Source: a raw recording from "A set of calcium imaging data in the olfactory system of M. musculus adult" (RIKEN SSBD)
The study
The authors use in vivo two-photon GCaMP imaging at several stages of the adult mouse olfactory system (sensory neuron cell bodies, their axon terminals in glomeruli, mitral/tufted cells) to compare activity during nasal airflow and during odors.

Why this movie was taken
It is one recording of many, not chosen for its content, from a series in which nasal airflow is increased (rates unknown). It shows olfactory bulb glomeruli; the labelled elements are inferred to be mitral/tufted cell dendrites. Artificial sniffing, one cycle per 0.6 s, is also inferred. Onset of the increase is not recorded; about 43 s is an estimate from sampled trials of the series. Both panels show the same 481 x 24 µm strip. Top, gray: GCaMP fluorescence (brighter when calcium rises). Bottom: dF/F against the mean of 36-41 s; black no change, red to yellow to white increases, blue to cyan decreases. 256 frames, 0.109 s apart, each the mean of 3 scans, from 36.0 to 63.9 s of a 70 s recording. The dF/F panel is blurred (4 µm); no motion or bleaching correction, so tissue movement can mimic signal changes.

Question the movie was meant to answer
Does calcium in this strip of the olfactory bulb change when nasal airflow is increased, and if so when, where and in which direction?

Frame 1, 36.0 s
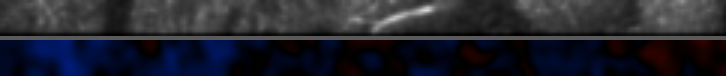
The strip crosses several olfactory bulb glomeruli, where axons of sensory neurons sharing one odorant receptor converge and excite the apical dendritic tufts of mitral and tufted cells. Granular patches of GCaMP-labelled neuropil, probably these tufts, are separated by dim gaps that could be glomerular borders, unlabelled juxtaglomerular cells or vessels. One bright, thin process beside a dim gap is probably a dendrite; its high resting signal may reflect more indicator or thickness rather than more activity.

In other work, many sensory neurons respond to air pressure as well as odorants, so each sniff can drive glomeruli without added odor. Periglomerular and granule cell inhibition then shapes mitral/tufted output, so stronger airflow could raise calcium in some glomeruli and lower it in others, or mainly shift its timing within the sniff. This experiment probes that by increasing airflow, probably several seconds from now.

For now the dendrites are near their resting level. Neuropil in two or three patches sits slightly below its own 36-41 s mean, while small spots, clearest in the outermost patch past the bright process, sit slightly above. With this frame inside the reference window, such weak, patchy deviations probably reflect sniff phase, spontaneous activity or noise; one frame cannot separate them.

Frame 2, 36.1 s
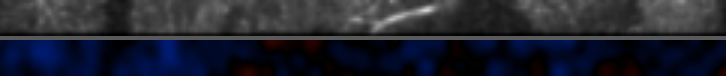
The mitral/tufted dendrites stay close to rest, with no calcium rise across this tenth of a second, about a sixth of the inferred sniff cycle. The outermost patch past the bright process slips as a whole from about 2% above its mean to 2% below, while other faint spots reshuffle. In other work, GCaMP signals in neuropil usually take a few hundred milliseconds to decay fully, but so small a decline within one frame is not too fast for calcium clearance, so a fading sniff response and noise both remain possible there.

The shallow dip in the neuropil on both sides of the first dim gap, at the end away from the bright process, is still present at about 5-6%. Its breadth and persistence would fit a low-calcium phase of the sniff cycle shared by many dendrites, but a small focus shift could do the same. A return above the mean within the next few frames, repeating every 0.6 s, would favor sniff-locked input.

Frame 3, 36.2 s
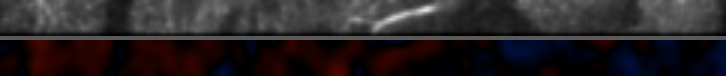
The mitral/tufted dendrites on both sides of the first dim gap have swung from about 6% below to almost 4% above their mean within a tenth of a second, and the rise extends along the bright process. The dim gap itself changes much less, so the shift follows the labelled neuropil. The return I said to look for has therefore happened once. It would fit receptor axons exciting several glomeruli together at one sniff phase, since GCaMP can rise this fast even though it decays more slowly.

The first patch past the wide dim area also moves up, but less, and is still just below its mean; the outermost patch has only begun to recover. Glomeruli with different receptors could be driven by different amounts or at different sniff phases. No sideways tissue shift above about 0.25 µm is measurable, though a small focus change is not excluded. The swing is well above the frame-to-frame jitter seen so far, but only repetition every 0.6 s would make it convincing as sniff-locked input.

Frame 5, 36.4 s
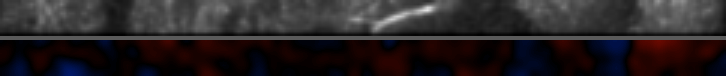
The dendrites before the bright process complete a brief calcium rise: it peaks at about 36.3 s, strongest in the neuropil just past the first dim gap at about 7% above its mean, then loses a third to a half of its swing within a tenth of a second, and part of the patch on the gap's far side drops below its mean. GCaMP in neuropil usually decays more slowly than it rises, and this fast-up, slower-down course fits a short burst of receptor axon input followed by calcium clearance; focus movement is still possible.

The outermost patch does the reverse, going from slightly below its mean to about 5% above it over two frames, across most of its visible width. That could be a glomerulus excited later in the sniff, as its receptor axons might dictate. The dim area bordering it dips slightly, but its dim signal makes such small changes noisy. Less than one inferred sniff cycle has passed, so the later phase needs to repeat.

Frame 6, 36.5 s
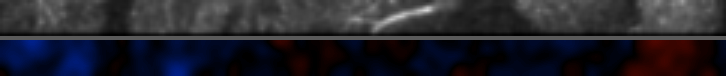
The mitral/tufted dendrites on both sides of the first dim gap drop below their mean again, by about 7% at the far end of the strip, while the gap itself hardly changes. A similar dip came at 36.0-36.1 s and a rise at 36.2-36.3 s, so the low phase returns after roughly half a second, close to the inferred 0.6 s sniff. This strengthens the sniff-locked reading, in which receptor axon input lapses between inhalations, but one return is not yet a rhythm. The next rise should come near 36.8-36.9 s.

The outermost patch stays about 5% above its mean while the dim area bordering it recovers. That makes a simple edge shift a weaker explanation and a later calcium rise in that glomerulus's dendrites more plausible: it peaks about 0.2 s after the others. Its opposite sign now would fit glomeruli with different sniff phases, though a slight focus tilt could also produce it.

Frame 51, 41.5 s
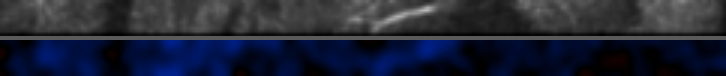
The mitral/tufted dendrites keep a regular sniff rhythm around an unchanged baseline, with no sustained shift before the estimated airflow increase. Neuropil on both sides of the first dim gap rises and falls eight times in this interval, peaking from about 36.9 to 41.1 s at a spacing of close to 0.6 s and swinging roughly 13 percentage points each time, while the gap changes far less. The last burst is typical: low at 40.9 s, up by 41.0 s, highest near 41.1 s, low again at 41.5 s.

The rapid rise and slower fall resemble a brief burst of receptor axon input each inhalation followed by calcium clearance. Airflow alone is known to lock receptor neurons to sniffing without added odor, partly through mechanosensation (PMC7378796), so no odorant is needed.

The outermost patch swings about half as much and peaks roughly a tenth of a second after the others in most cycles. A rigid tissue movement would hardly give one glomerulus its own delay, so a later sniff phase there fits better. The bright process swings in step with the nearby neuropil.

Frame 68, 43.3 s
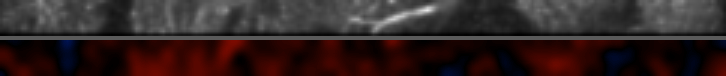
The mitral/tufted dendrites are still cycling around baseline at about the estimated onset of the airflow increase, and no sustained response has appeared. Neuropil just past the first dim gap is raised at 42.9-43.0 s, dips by 43.2 s, then jumps above its mean within one frame at 43.3 s. Bursts have come every 0.6 s through this interval too, which is what sniff-timed receptor axon input should do.

The glomeruli differ slightly within the cycle. Neuropil at the far end turns down about a frame before its neighbor across the gap in the last two cycles, sinks deepest at 43.2 s, and climbs back only to about its mean, though by nearly as many points as the neighbor. Its receptor axons may fire a little earlier in the sniff.

At 43.3 s the neuropil just past the gap and the first patch past the wide dim area reach the top of their earlier range or slightly above it. This could be an ordinary inhalation or the first sign of a larger response; one frame cannot tell.

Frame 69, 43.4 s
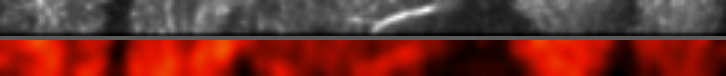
The mitral/tufted dendrites now show their first strong response: within a tenth of a second, calcium climbs in every glomerular patch along the strip, to 17-31% above baseline, well beyond the earlier swings, and the GCaMP neuropil itself is visibly brighter. The rise is steepest on both sides of the first dim gap and in the first patch past the wide dim area. It is weaker toward the bright process and in the outermost patch, while the dim areas stay near baseline. A focus shift is unlikely to match the neuropil so closely on both sides of each gap, so calcium entry is the better reading.

The timing fits the estimated airflow increase. Stronger flow probably makes many sensory neurons fire together, through pressure sensitivity or trace odorants, and their axons release glutamate in many glomeruli at once.

The rise comes on the upstroke due from the 0.6 s rhythm, as if one inhalation had become much more effective. The far-end glomerulus, low a moment ago, gains about as much as its neighbor, so it is not weakly driven. Whether this is one large sniff response or a sustained shift is still open.

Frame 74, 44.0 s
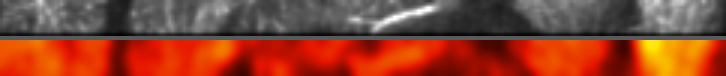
The mitral/tufted dendrites carry the response into a second cycle. Neuropil on both sides of the first dim gap peaks around 43.5-43.7 s, sinks to a trough at 43.9 s that is still over 20% above baseline, and climbs again at 44.0 s. That rise comes about 0.6 s after the first, matching the inferred sniff, so receptor axons are probably delivering a stronger burst each cycle before calcium fully clears.

The glomeruli differ in timing and strength. The first patch past the wide dim area peaks by about 43.7 s and declines, whereas the outermost patch keeps climbing until 43.8 s, becomes the strongest at about 71%, stays high through the others' trough and is still falling at 44.0 s as they rise. Its weakness at 43.4 s was therefore a late start, the same delay of about a tenth of a second it showed before the increase. Its receptor neurons may fire later in each sniff.

The dim areas rise too, from 43.5-43.7 s, but only by about 10-18%, perhaps from out-of-focus dendrites.

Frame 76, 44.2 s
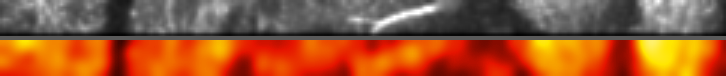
The mitral/tufted dendrites build up a second burst in every glomerular patch, which argues against a single large sniff response. Neuropil on both sides of the first dim gap gains most by 44.1 s and then levels off near 50% above baseline, higher than in the first burst, while the two patches beyond the wide dim area keep climbing to 44.2 s. Because each burst starts before calcium has cleared from the last, responses probably sum, although the first patch past the wide dim area only matches its first peak.

The outermost patch is again late: it was still falling at 44.0 s when its neighbors had turned up, and rises only from 44.1 s. A fixed delay in sniff phase fits this repeat, and it remains the highest, at about 70%, so it is also the most strongly driven or the least inhibited.

The bright process brightens along its length. The dim areas rise by only about 16-23%, well below the patches they separate, which argues against a general brightness or focus change, though out-of-focus signal probably contributes there.

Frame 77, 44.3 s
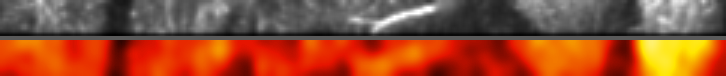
The mitral/tufted dendrites start to come down from the second burst, except in the outermost glomerulus. Calcium falls by about a tenth of baseline in the neuropil on both sides of the first dim gap and in the first patch past the wide dim area, and slightly along the bright process, but stays well above baseline. The first burst also turned down within a few tenths of a second, so receptor axon input has probably lapsed between inhalations, perhaps helped by periglomerular inhibition, while calcium is pumped out. If so, the next trough should come near 44.5 s.

The outermost patch instead still climbs, to about 76%, its highest value so far, and the high signal evens out across its width. It peaked late in the first cycle too, so it is following the same burst with a delay of one to two frames. Later receptor firing would explain that; slower glutamate or calcium clearance could add to it. The first dim gap barely changes while both flanks fall, which argues against a general focus shift.

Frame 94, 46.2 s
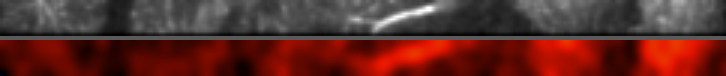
The mitral/tufted dendrites are losing most of their response to the presumed airflow increase within about two seconds, yet keep cycling with the sniff. Successive far-end peaks fall from about 52% to 41, 37 and 23%, and outermost ones from 76% to 59, 41 and 27%. Before the bright process, calcium is lowest at 45.7 s, jumps by 45.8 s, stays up through 46.0 s and is low again at 46.2 s. Receptor axons therefore probably still fire each sniff but release less glutamate, through receptor neuron adaptation or presynaptic inhibition; adaptation of this glutamate signal over repeated inhalations is common with odorants (PMC8059884). A transient airflow change is also possible.

Glomeruli keep their own phases: the first patch past the wide dim area peaks near 46.1 s, and the outermost patch is lowest around 46.0 s and still rises at 46.2 s while the others fall, again about a tenth of a second late.

The bright process decays least, with peaks still near 40%, and stays raised in its neighbors' troughs. It nevertheless swings by about 10-15 points each sniff, so slow calcium clearance alone does not explain it; continuing input is likelier, though a small focus shift could contribute.

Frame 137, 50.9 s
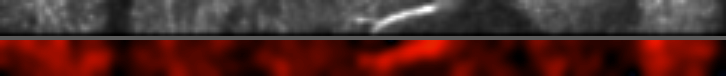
The mitral/tufted dendrites have lost nearly all of the sustained response, about seven seconds after it began, but still follow every sniff. At 50.4-50.6 s most neuropil is within a few percent of its earlier baseline, and part of the patch just past the first dim gap dips below it. If airflow is still raised, receptor neuron adaptation or presynaptic inhibition has probably cut transmitter release further.

The glomeruli have decayed unequally. The far-end one gives the clearest burst, jumping to about 20% by 50.7 s and easing by 50.9 s. Its neighbor still swings about as much as before the increase, and the first patch past the wide dim area swings about half as much, though more than it did then. The outermost patch is still low at 50.7 s and climbs through 50.9 s, so its lag recurs.

The bright process stays some 18% above baseline in the troughs and swings up with each sniff, which favors maintained calcium entry over slow clearance. A simple return of airflow to its old level would not leave it this high, although weak dips beside it would also fit a slight shift.

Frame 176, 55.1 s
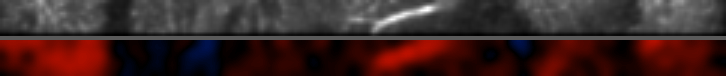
The mitral/tufted dendrites now divide sharply by glomerulus: the far-end one still responds strongly to each sniff, while its neighbor across the first dim gap is back to modest swings around its old baseline. Far-end calcium falls to about baseline at 54.7 s, jumps by 54.8 s, peaks near 26% at 54.9-55.0 s and is falling by 55.1 s. The neighbor goes from about 5% below baseline at 54.7 s to 6% above at 55.0 s and dips again at 55.1 s, a swing only slightly smaller than before the increase. So it has lost the extra response, not its sniff input. Because the strong burst stops at the gap, local input explains it better than a focus shift. The far-end receptor axons have probably adapted less, while adaptation or inhibition from neighboring glomeruli may hold the others down; slight bleaching could add to the dips.

The outermost patch again lags, weakly, rising as late as 55.0 s and still up at 55.1 s. The bright process stays raised throughout but also swings by about 10 points with each sniff, so it follows the rhythm on top of a maintained rise.

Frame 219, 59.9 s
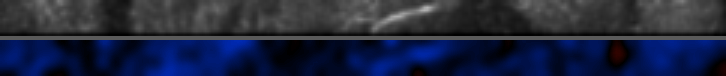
The mitral/tufted dendrites lose the response abruptly about 12 s after it began. The far-end glomerulus gives a last burst of about 18% at 55.5 s; the next, near 56.0 s, reaches only 3%, and by 56.3-56.5 s every patch is below its pre-onset baseline. The bright process drops from about 17% to near baseline within 0.3 s and is about 10% below it at 56.5 s. A step this fast along the whole strip is not bleaching. The simplest guess is that airflow has fallen back, leaving receptor axons adapted or presynaptically inhibited, so that they release less glutamate than before the increase. With odorants, suppressed mitral/tufted calcium nearly always comes with suppressed glutamate input (PMC8059884). The process keeps its width and the gap its borders, so a large focus or sideways shift is unlikely, though a small one is possible.

The sniff rhythm survives at reduced size, about 11 points at the far end and 8 in its neighbor. Calcium is lowest at 59.4-59.5 s, partly recovers by 59.6-59.7 s and dips slightly again at 59.9 s. The outermost patch stays about 10% low, with only faint swings, and the bright process cycles with the neuropil.

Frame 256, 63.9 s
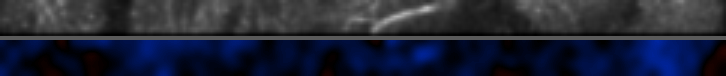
The mitral/tufted dendrites still follow the sniff, but from a level mostly below their pre-onset baseline. The far-end glomerulus recovers best: its bursts pass baseline from about 61.4 s and reach about 6% near 62.1 s, then weaken. Its calcium sinks from near baseline at 63.4 s to its lowest at 63.7 s and returns almost to baseline by 63.9 s, close to one inferred sniff. The neighbor across the first dim gap recovers a frame later and less fully. Receptor axons probably still excite the glomeruli each cycle, but without the strong bursts that followed the presumed airflow increase.

The outermost glomerulus, once the strongest responder, stays 4-11% low and swings only by about 3 points, perhaps from depressed transmitter release or lingering inhibition, though local focus drift could also do this. Partial recovery at the far end does not fit uniform bleaching. The bright process stays lowest, cycling with the neuropil, and no sideways movement above about 0.25 µm accompanies this.

Overall, calcium rose in all patches near 43.4 s, decayed unequally, dropped in a step at about 56 s and ended slightly low; whether airflow fell back remains unknown.

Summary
In glomeruli, receptor neuron axons excite mitral/tufted dendrites, while periglomerular cells limit that drive. From 36.0 to 43.3 s the presumed dendrites cycled around baseline every 0.60 s, by about 13 percentage points on both sides of the first dim gap and about half that elsewhere in the glomerular patches, matching the inferred sniff. Near 43.4 s calcium rose in every patch within a frame or two, on an upstroke of that rhythm. A second burst about 0.6 s later (44.0-44.3 s) began before calcium had cleared, so responses probably summed, reaching about 50% next to the first gap and 76% in the outermost glomerulus.

By 46.2 s the response had shrunk in most patches, and by 50.9 s it was nearly gone in several, though sniff-locked swings continued everywhere and the far-end glomerulus still burst strongly at 55 s. The bright process stayed raised longest. Between about 55.6 and 56.5 s all patches and the process fell below baseline, and weaker cycling went on to 63.9 s. Adaptation or presynaptic inhibition probably caused the early decline; a drop in airflow could explain the later step.

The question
Yes for calcium, partly for the cause. Calcium changes clearly, but its link to airflow rests on an estimated onset. The increase starts at 43.4 s, spans all patches and is strongest around 44.0-44.3 s, peaking highest in the outermost glomerulus. The dim areas rise only about 16-23% then, which supports a neuropil response over a general focus shift. The response decays unequally (46.2, 50.9, 55.1 s) and ends about 12 s after it began, with most of the strip slightly below baseline (59.9, 63.9 s). That step is too fast for bleaching, and no sideways shift above about 0.25 µm accompanies it; without an airflow record, reduced drive, inhibition or a small focus change remain possible. The pre-onset rhythm is clear and regular, though nasal pressure was not recorded.

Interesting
1. Neighboring glomeruli adapt unequally: at 55 s the far-end one swings by about 25 points per sniff, while its neighbor is back to roughly its pre-onset swing of 11-13 points around baseline. The neighbor has lost the extra response, not its sniff input. Receptor types may differ in airflow sensitivity or adaptation, or inhibition may differ. Fairly sure of the difference, unsure of the cause; image axon terminals and dendrites together over repeated trials, with and without GABA-B block.

2. The outermost glomerulus lags the others by about 0.1 s before, during and after the response, including the burst at 44.1 s. A delay that persists as amplitude changes tenfold suggests its own sniff phase, and latency differences of this order occur in the glutamate input to other glomeruli (PMC8059884). It also argues against rigid movement as the source of the rhythm. Sure of the lag, unsure of its origin; record nasal pressure and vary sniff rate and flow.

3. The bright process stays raised for about 12 s while still following each sniff, then drops to near baseline within about 0.3 s and below it soon after, with its width unchanged. That speed argues against bleaching and slow calcium clearance. Maintained input that stops, followed by suppression, would fit; a small tissue shift tied to airflow is less likely but not excluded. Unsure of the cause; record flow and add a calcium-insensitive structural label.

